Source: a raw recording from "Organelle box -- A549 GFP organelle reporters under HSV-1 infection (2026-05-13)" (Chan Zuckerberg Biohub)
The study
Live A549 human lung adenocarcinoma cells, each well carrying one GFP-tagged organelle marker, were left uninfected or infected with mCherry-tagged herpes simplex virus 1 at MOI 3 and imaged by spinning-disk confocal.

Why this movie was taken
It is one uninfected field (well D5) from a collection comparing organelles with and without infection; infected cells with this marker are in well C5. Nobody chose it for what it shows. Four panels show the same field: top left, GFP-RAB11A (recycling endosomes), a maximum projection that may not span the whole cell depth; top right, label-free phase reconstructed from brightfield, one plane; bottom left, the virus's mCherry channel, one plane; bottom right, Hoechst (DNA), one plane. Eight frames, at 0, 3, 6, 9, 12, 15, 18 and 21 h after virus was added to the infected wells; 0.352 µm per pixel. Cells can move, divide or detach unseen between frames. Contrast is fixed, with gamma 0.7 on fluorescence; the brightest parts can saturate. Bleaching, drift and focus are uncorrected. Fields of one well may overlap and are not independent replicates.

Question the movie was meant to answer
Without virus, do the RAB11A signal, cell shape and number, nuclei and mCherry channel change over 21 h, and if so how?

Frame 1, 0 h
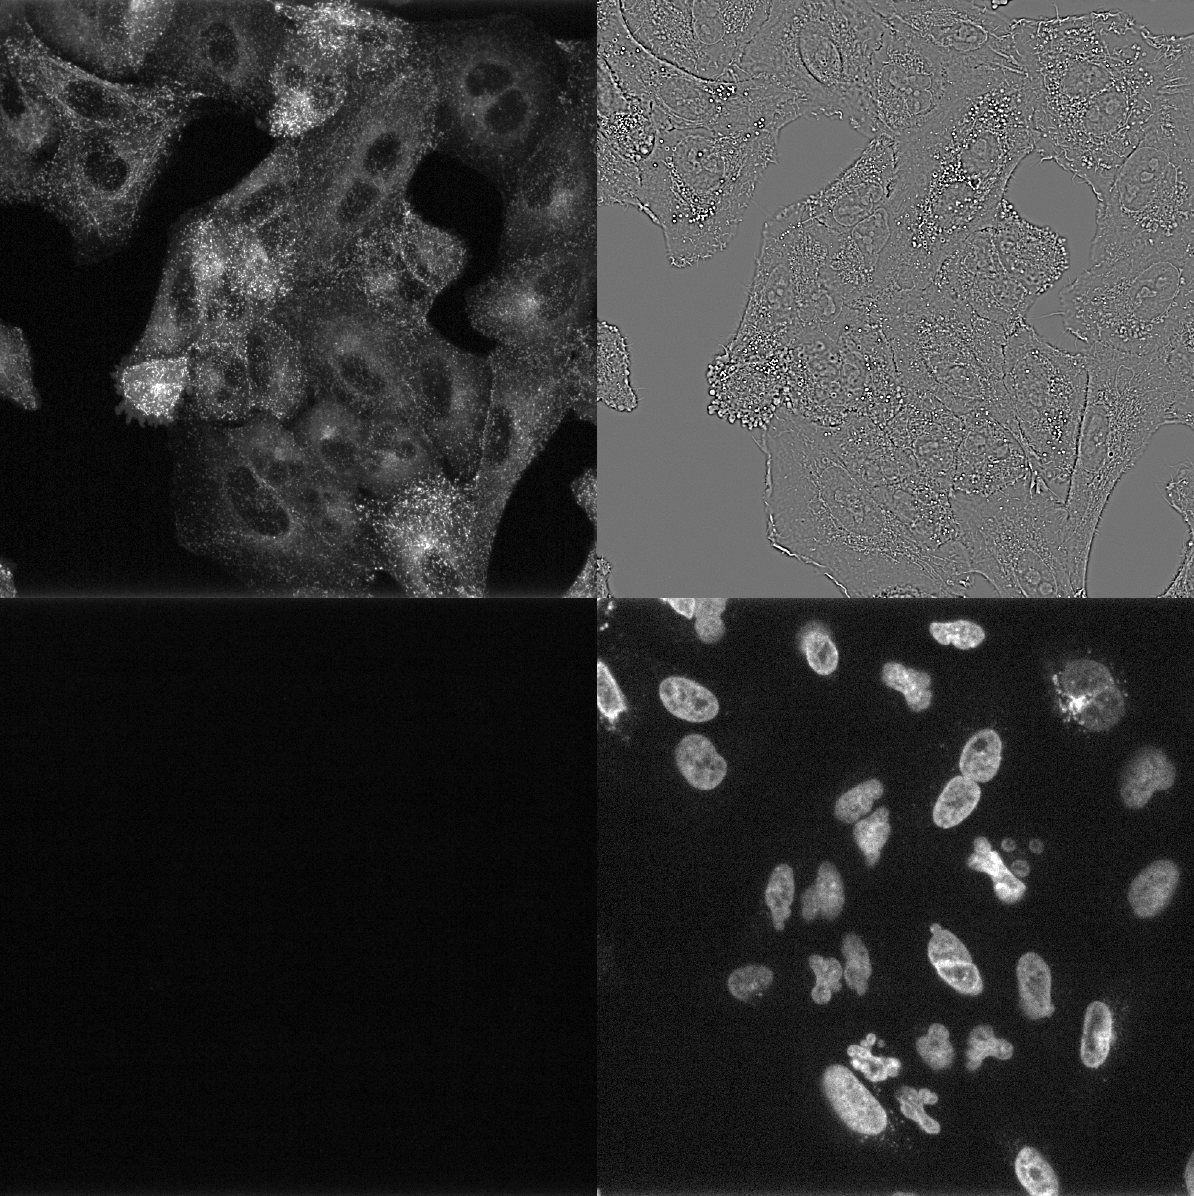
RAB11A is a small GTPase that, in its GTP-bound form, sits on recycling endosomes. It recruits motors and tethers that return internalised receptors and membrane to the cell surface, often by way of a cluster near the centrosome. Herpesviruses depend on host membrane traffic for assembly and exit, so this uninfected A549 field shows how much the compartment, the cells and their nuclei change over 21 h without virus.

At the start the cells form spread, cohesive islands with free edges facing bare substrate, leaving room to migrate or divide. GFP-RAB11A marks scattered cytoplasmic puncta, and several cells concentrate it beside the nucleus, as expected of a pericentrosomal recycling compartment; diffuse signal around dark nuclei is probably cytosolic protein. Brightness differs greatly between neighbours, through expression or, in the projection, cell thickness: the brightest include a compact, knobbly-edged cell at an island margin. Refractile granules, probably lipid droplets or other vesicles, crowd around many nuclei.

Many nuclei are smooth ovals, but others are lobed, and some have small DNA bodies resembling micronuclei beside them. At least one cell appears binucleate. These abnormalities therefore exist without virus. The mCherry channel shows no cell-associated signal, consistent with no infection.

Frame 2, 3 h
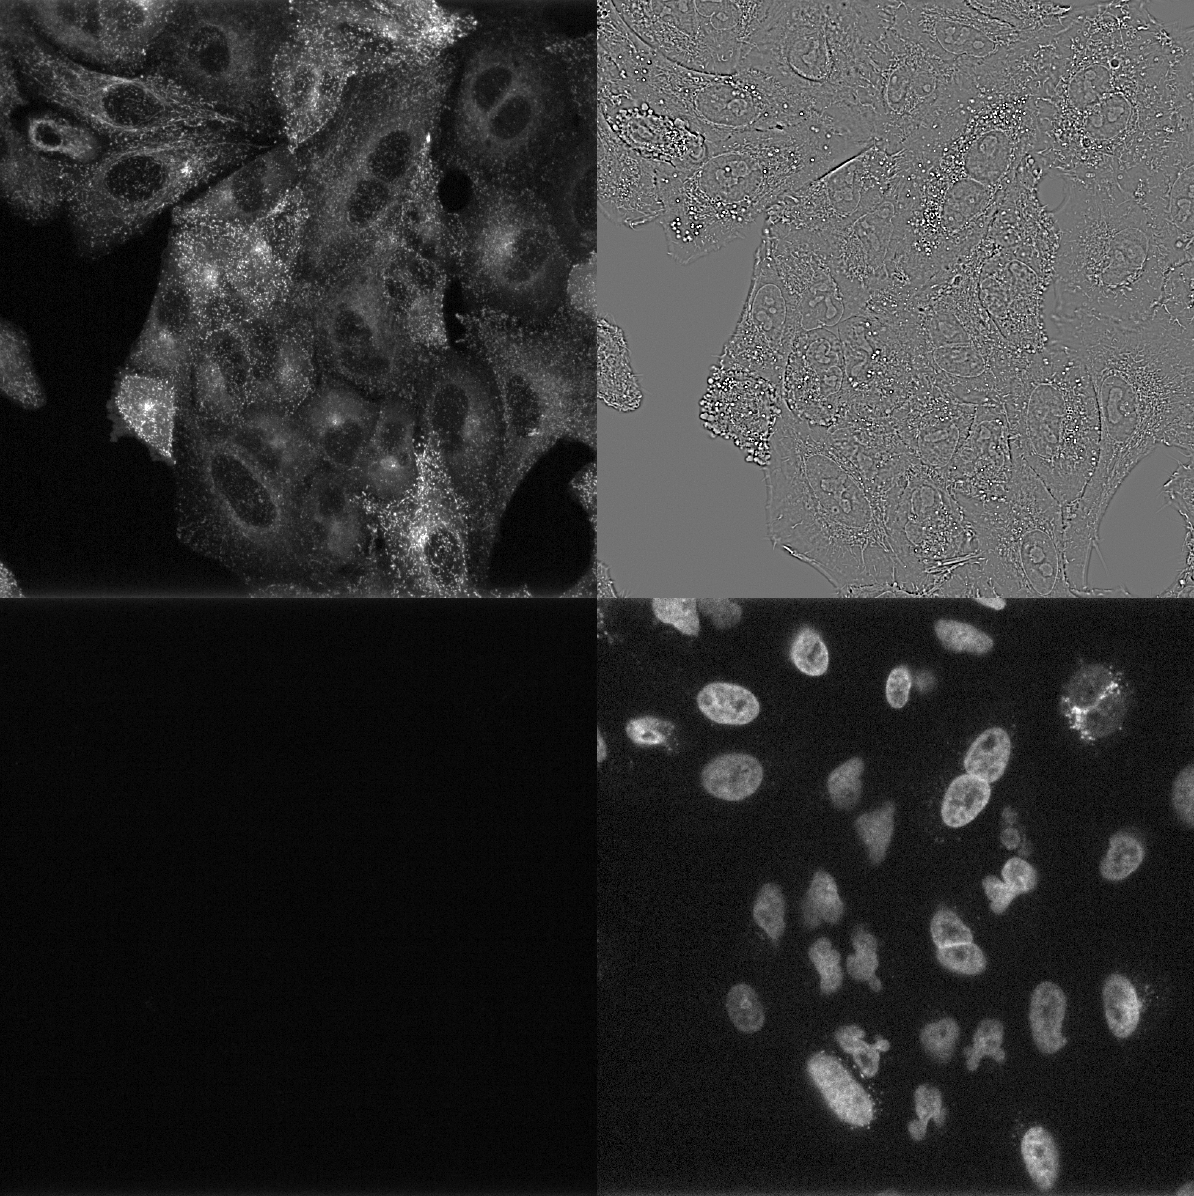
The uninfected cells are migrating and spreading, narrowing the open space inside the island. Cells of the upper-left group have met the main island along a straight border, and those on either side of the right-hand gap have advanced until only small openings remain, yet free area over the whole field falls only from about 19 to 16%. This is probably actin-driven protrusion followed by new cell-cell contact. Movement rather than division accounts for most of the added coverage, as no mitotic figure is visible and the number of nuclei hardly changes.

The recycling compartment moves with the cells. The compact marginal cell keeps a bright RAB11A focus, while the brightest cell at the lower edge has elongated, with puncta strung along its narrow extension, perhaps on microtubules. In the upper-left group RAB11A also lines up in strands around two oval nuclei. A granular cell beside them has a small, intensely stained nucleus inside a bright RAB11A ring, perhaps a stressed or engulfed cell. Most others keep scattered puncta, with no field-wide shift.

Nuclei change shape as their cells move: an indented one in the upper-left group has rounded out, and a lobed one has folded differently while its micronuclei-like bodies persist. The paired nuclei remain together, supporting binucleation. The mCherry channel still shows no cell signal.

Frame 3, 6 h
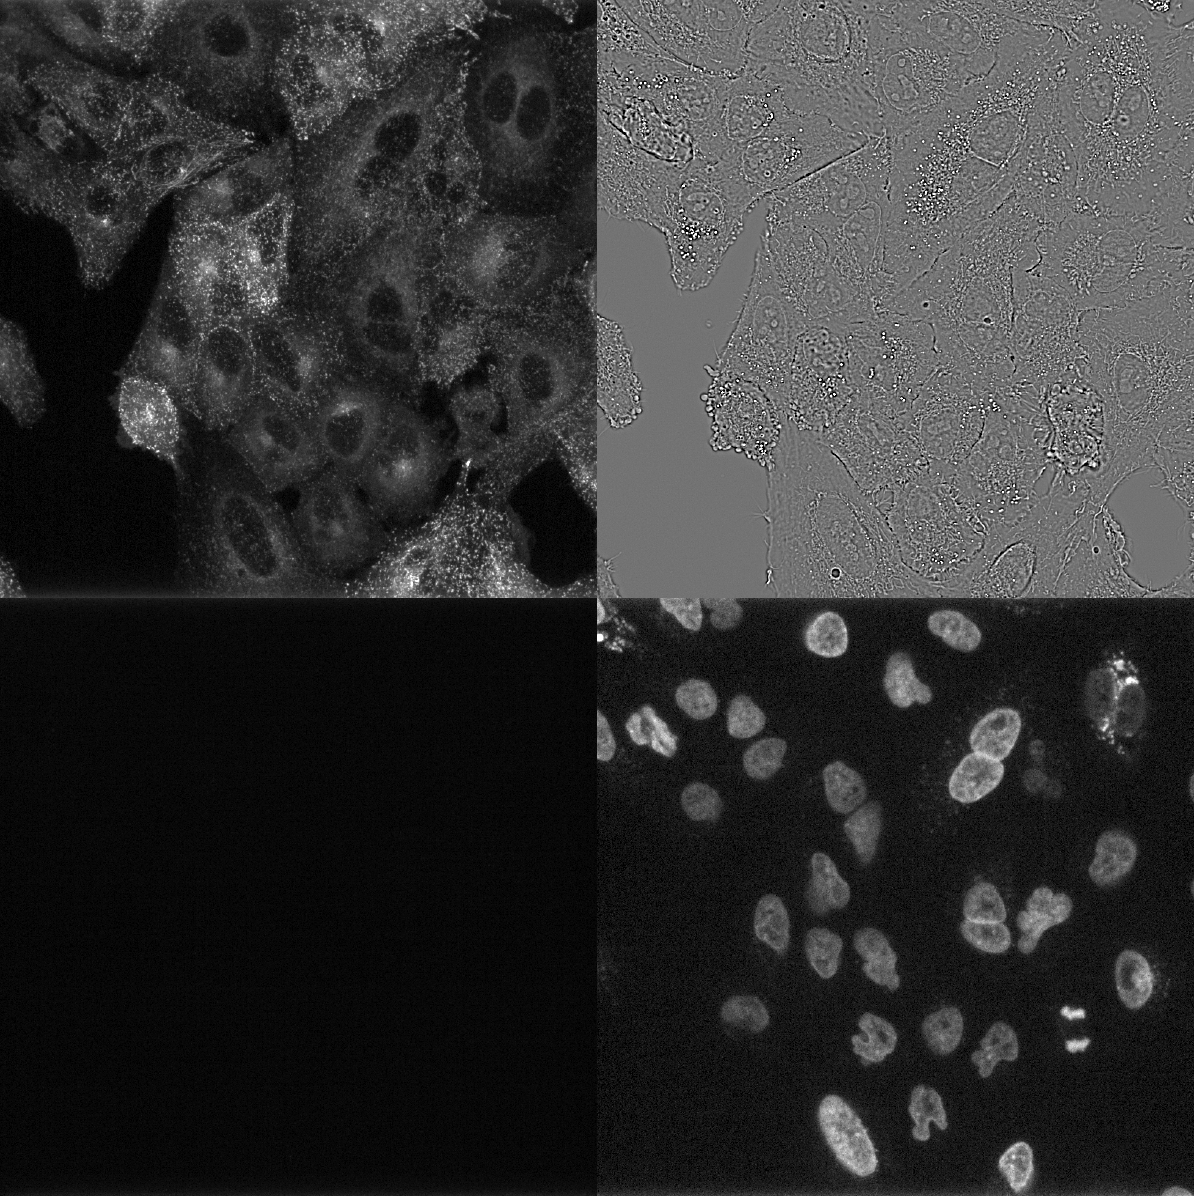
The uninfected cells are now proliferating as well as migrating. In the lower-right part of the island, one cell is in anaphase: its chromosomes form two compact, parallel plates, probably from the elongated nucleus that lay there at 3 h. Its body has rounded up, with fine retraction fibres holding it to the substrate and small gaps opening beside its neighbours. In the upper-left group, four small, round nuclei replace two large ovals, so both cells probably divided unseen and their daughters have already respread. One of these daughters now pushes a tongue into the open space.

RAB11A stays punctate, but its arrangement follows cell shape: the compact marginal cell's focus has weakened a little, and the bright lower cell has broadened, spreading puncta through its body. In the anaphase cell RAB11A is spread through the cytoplasm, with no gathering at the spindle poles resolved; in other cells Rab11 endosomes are likewise distributed through the cytoplasm in metaphase and anaphase (PMC12395799).

The paired nuclei persist, as do lobed ones. The mCherry channel still shows no cell signal.

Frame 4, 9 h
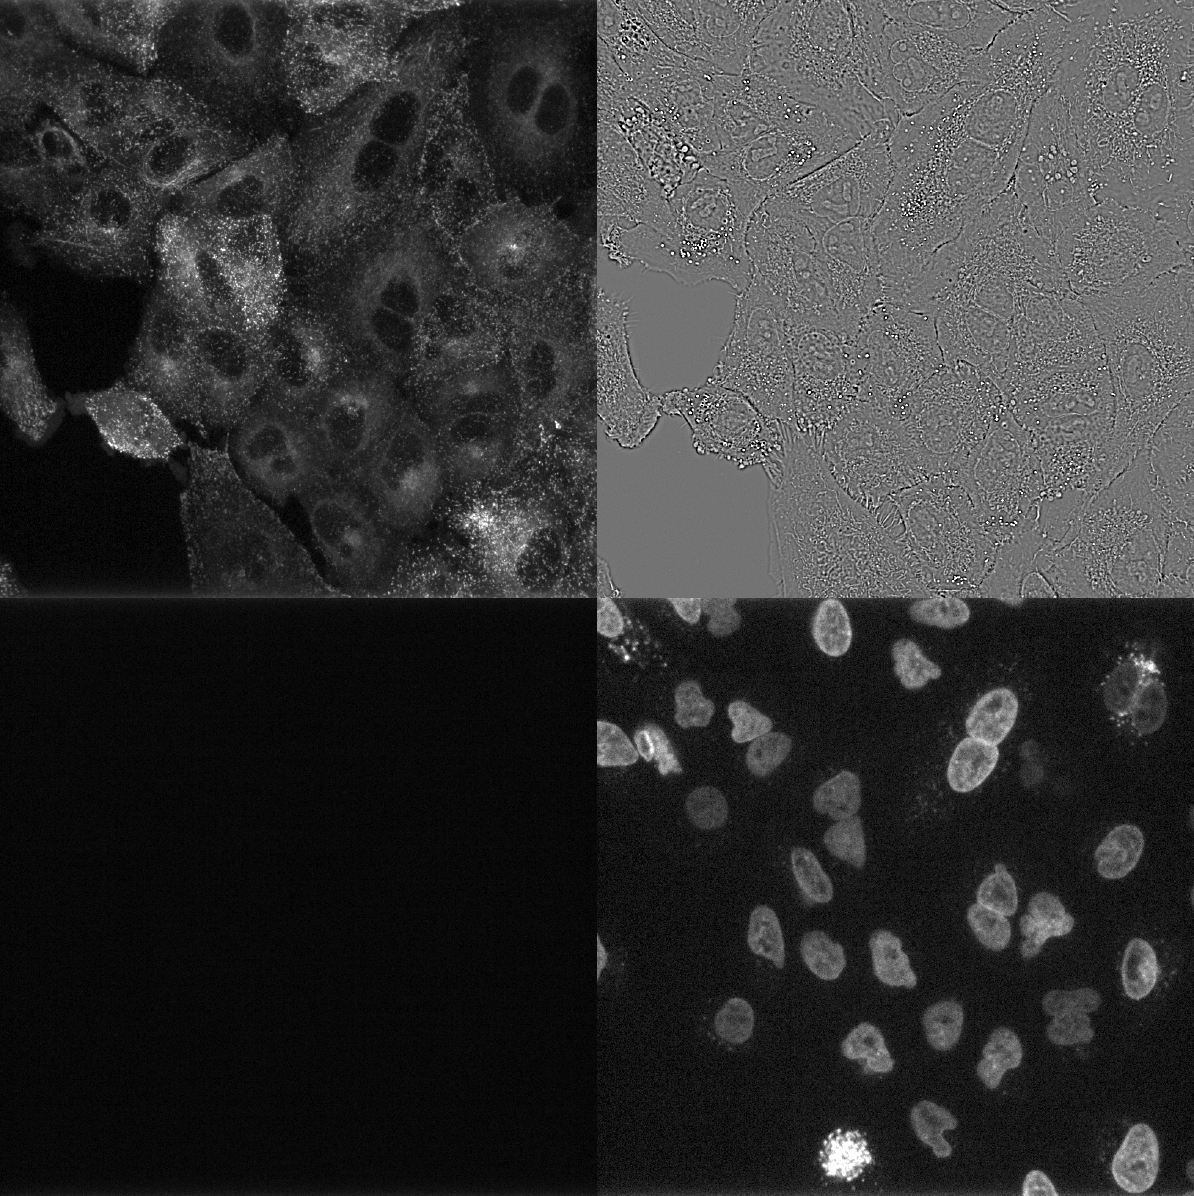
Proliferation continues without virus: one division is finishing as another begins. The 6 h anaphase cell has flattened again, and its chromosomes have decondensed into two faint, closely apposed nuclei. RAB11A gathers in weak foci on their outer, opposite sides, as expected if recycling endosomes have reassembled around centrosomes inherited at the spindle poles. A thin RAB11A line between the nuclei hints at a new border, though whether the cell has fully separated is unclear. The very large nucleus near the lower margin is now a round cluster of intensely stained, separate chromosomes. RAB11A no longer outlines a clear nuclear void there, so the envelope has probably broken down, suggesting prometaphase, although the cell remains spread. A fissure has opened beside it, perhaps from early retraction.

Elsewhere, spreading has nearly closed the right-hand gap, where a cell keeps the strong juxtanuclear RAB11A cluster it has shown since the start. The compact marginal cell stretches to meet the isolated left-hand cell. Two of the round upper-left nuclei have become indented, so nuclear shape changes within hours. The binucleate pairs persist, and mCherry remains blank.

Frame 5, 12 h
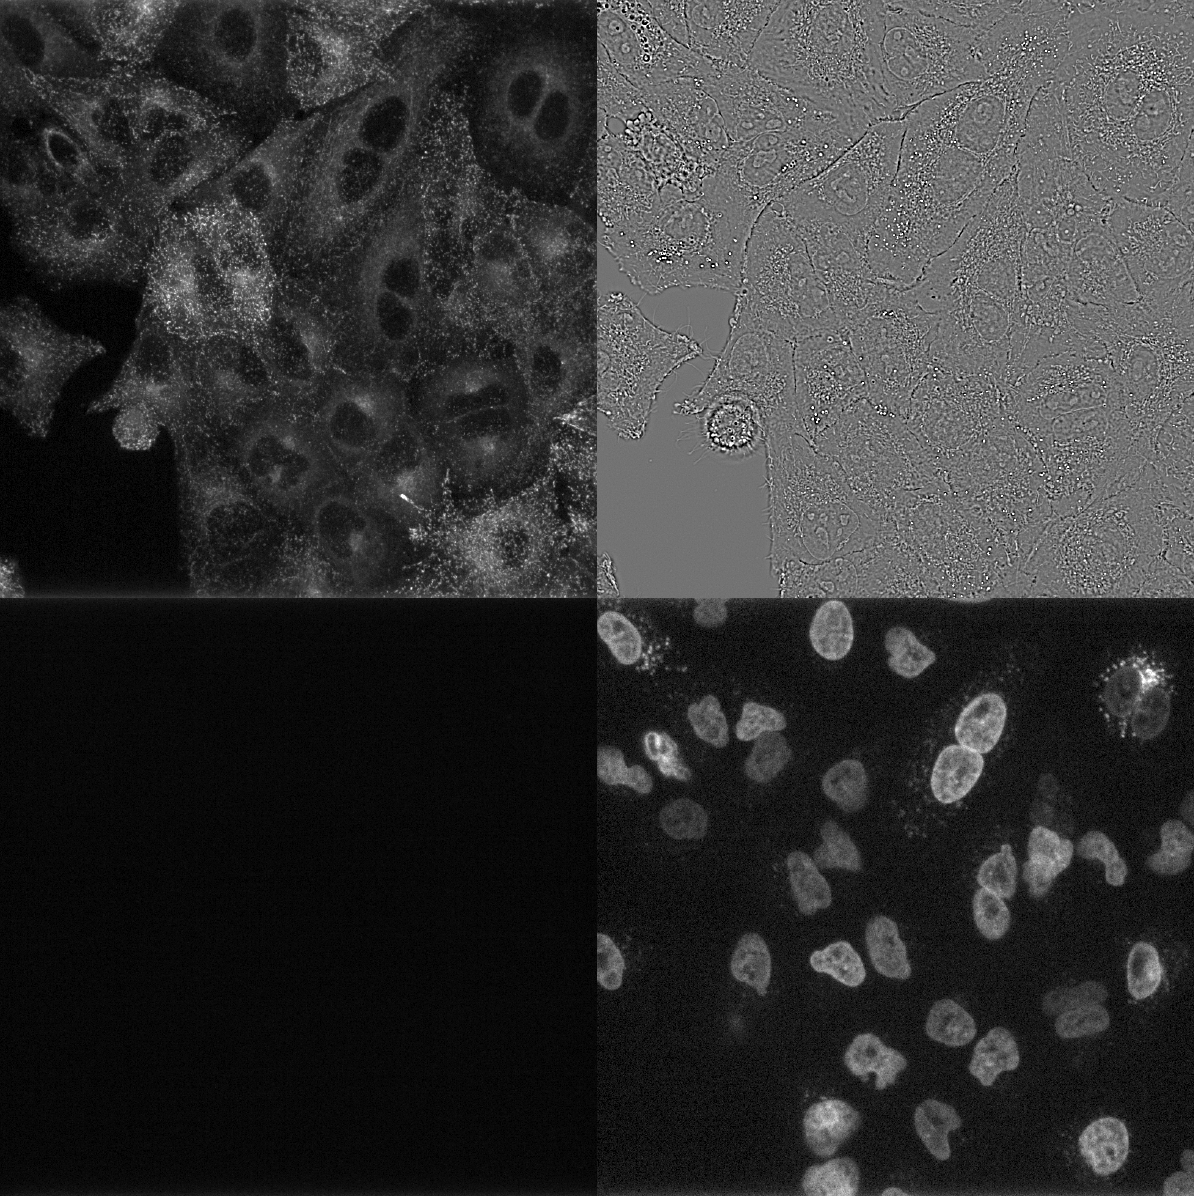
Division and rounding continue without virus. Two interphase nuclei now lie where the lower-margin cell was in prometaphase. They are probably its daughters: their chromatin has decondensed, RAB11A again outlines a nuclear void in the upper one, and respreading has closed the fissure. The right-hand cell has probably divided unseen too: two lobed nuclei replace its single large oval, with a cell border between them. Each of the two cells has its own, weaker RAB11A cluster, so both probably inherited part of the compartment. The compact marginal cell has lost its contact with the isolated cell and rounded up, leaving fine retraction fibres. Its DNA is only a faint blur, perhaps because the nucleus rose out of the plane, so mitotic rounding and detachment or death cannot be separated.

The 6 h anaphase cell's nuclei are still parallel and closely apposed, but a thin, continuous RAB11A line now runs between them and past one end, with a RAB11A cluster on each outer side. This is probably a border between daughters, making failed cytokinesis less likely. The upper-left cell with large vesicles keeps its crumpled, strongly stained nucleus inside a RAB11A rim, suggesting stress or engulfment.

RAB11A therefore reorganises locally, with no shared trend in position. mCherry remains blank.

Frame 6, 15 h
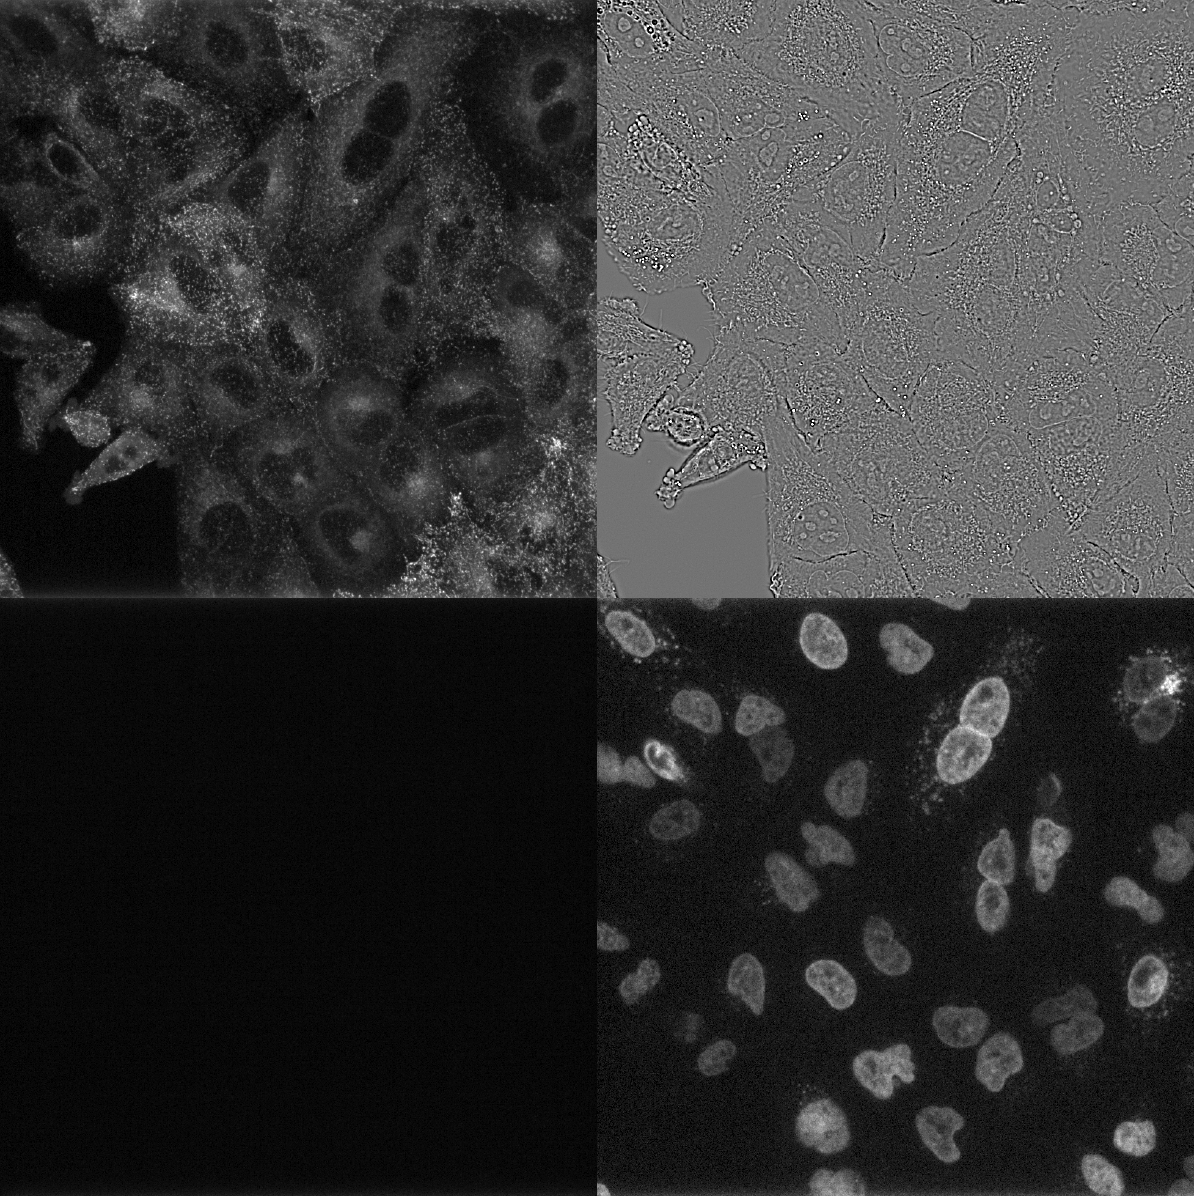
The uninfected cells keep dividing. The rounded marginal cell was most likely in mitosis: two small cells now occupy its place, each with its own DNA and RAB11A signal, which argues against the death or detachment left open at 12 h. One has stretched into a spindle and has a knobbly tip, as daughters often do while reattaching. The RAB11A-rich cell at the lower right has probably divided unseen too, since two smaller nuclei replace its large one amid bright puncta, so both daughters seem to inherit the compartment. The isolated left-hand cell has narrowed and now has a second nucleus nearby, from division or a neighbour entering.

Cells have largely sealed the long seam between the upper-left group and the main island. The thin RAB11A line between the 6 h anaphase cell's nuclei persists, as expected of a lasting border between daughters. The stressed upper-left cell keeps its crumpled nucleus and RAB11A rim, while a lobed nucleus mid-island has smoothed. RAB11A shows no shared change in position, and mCherry remains blank.

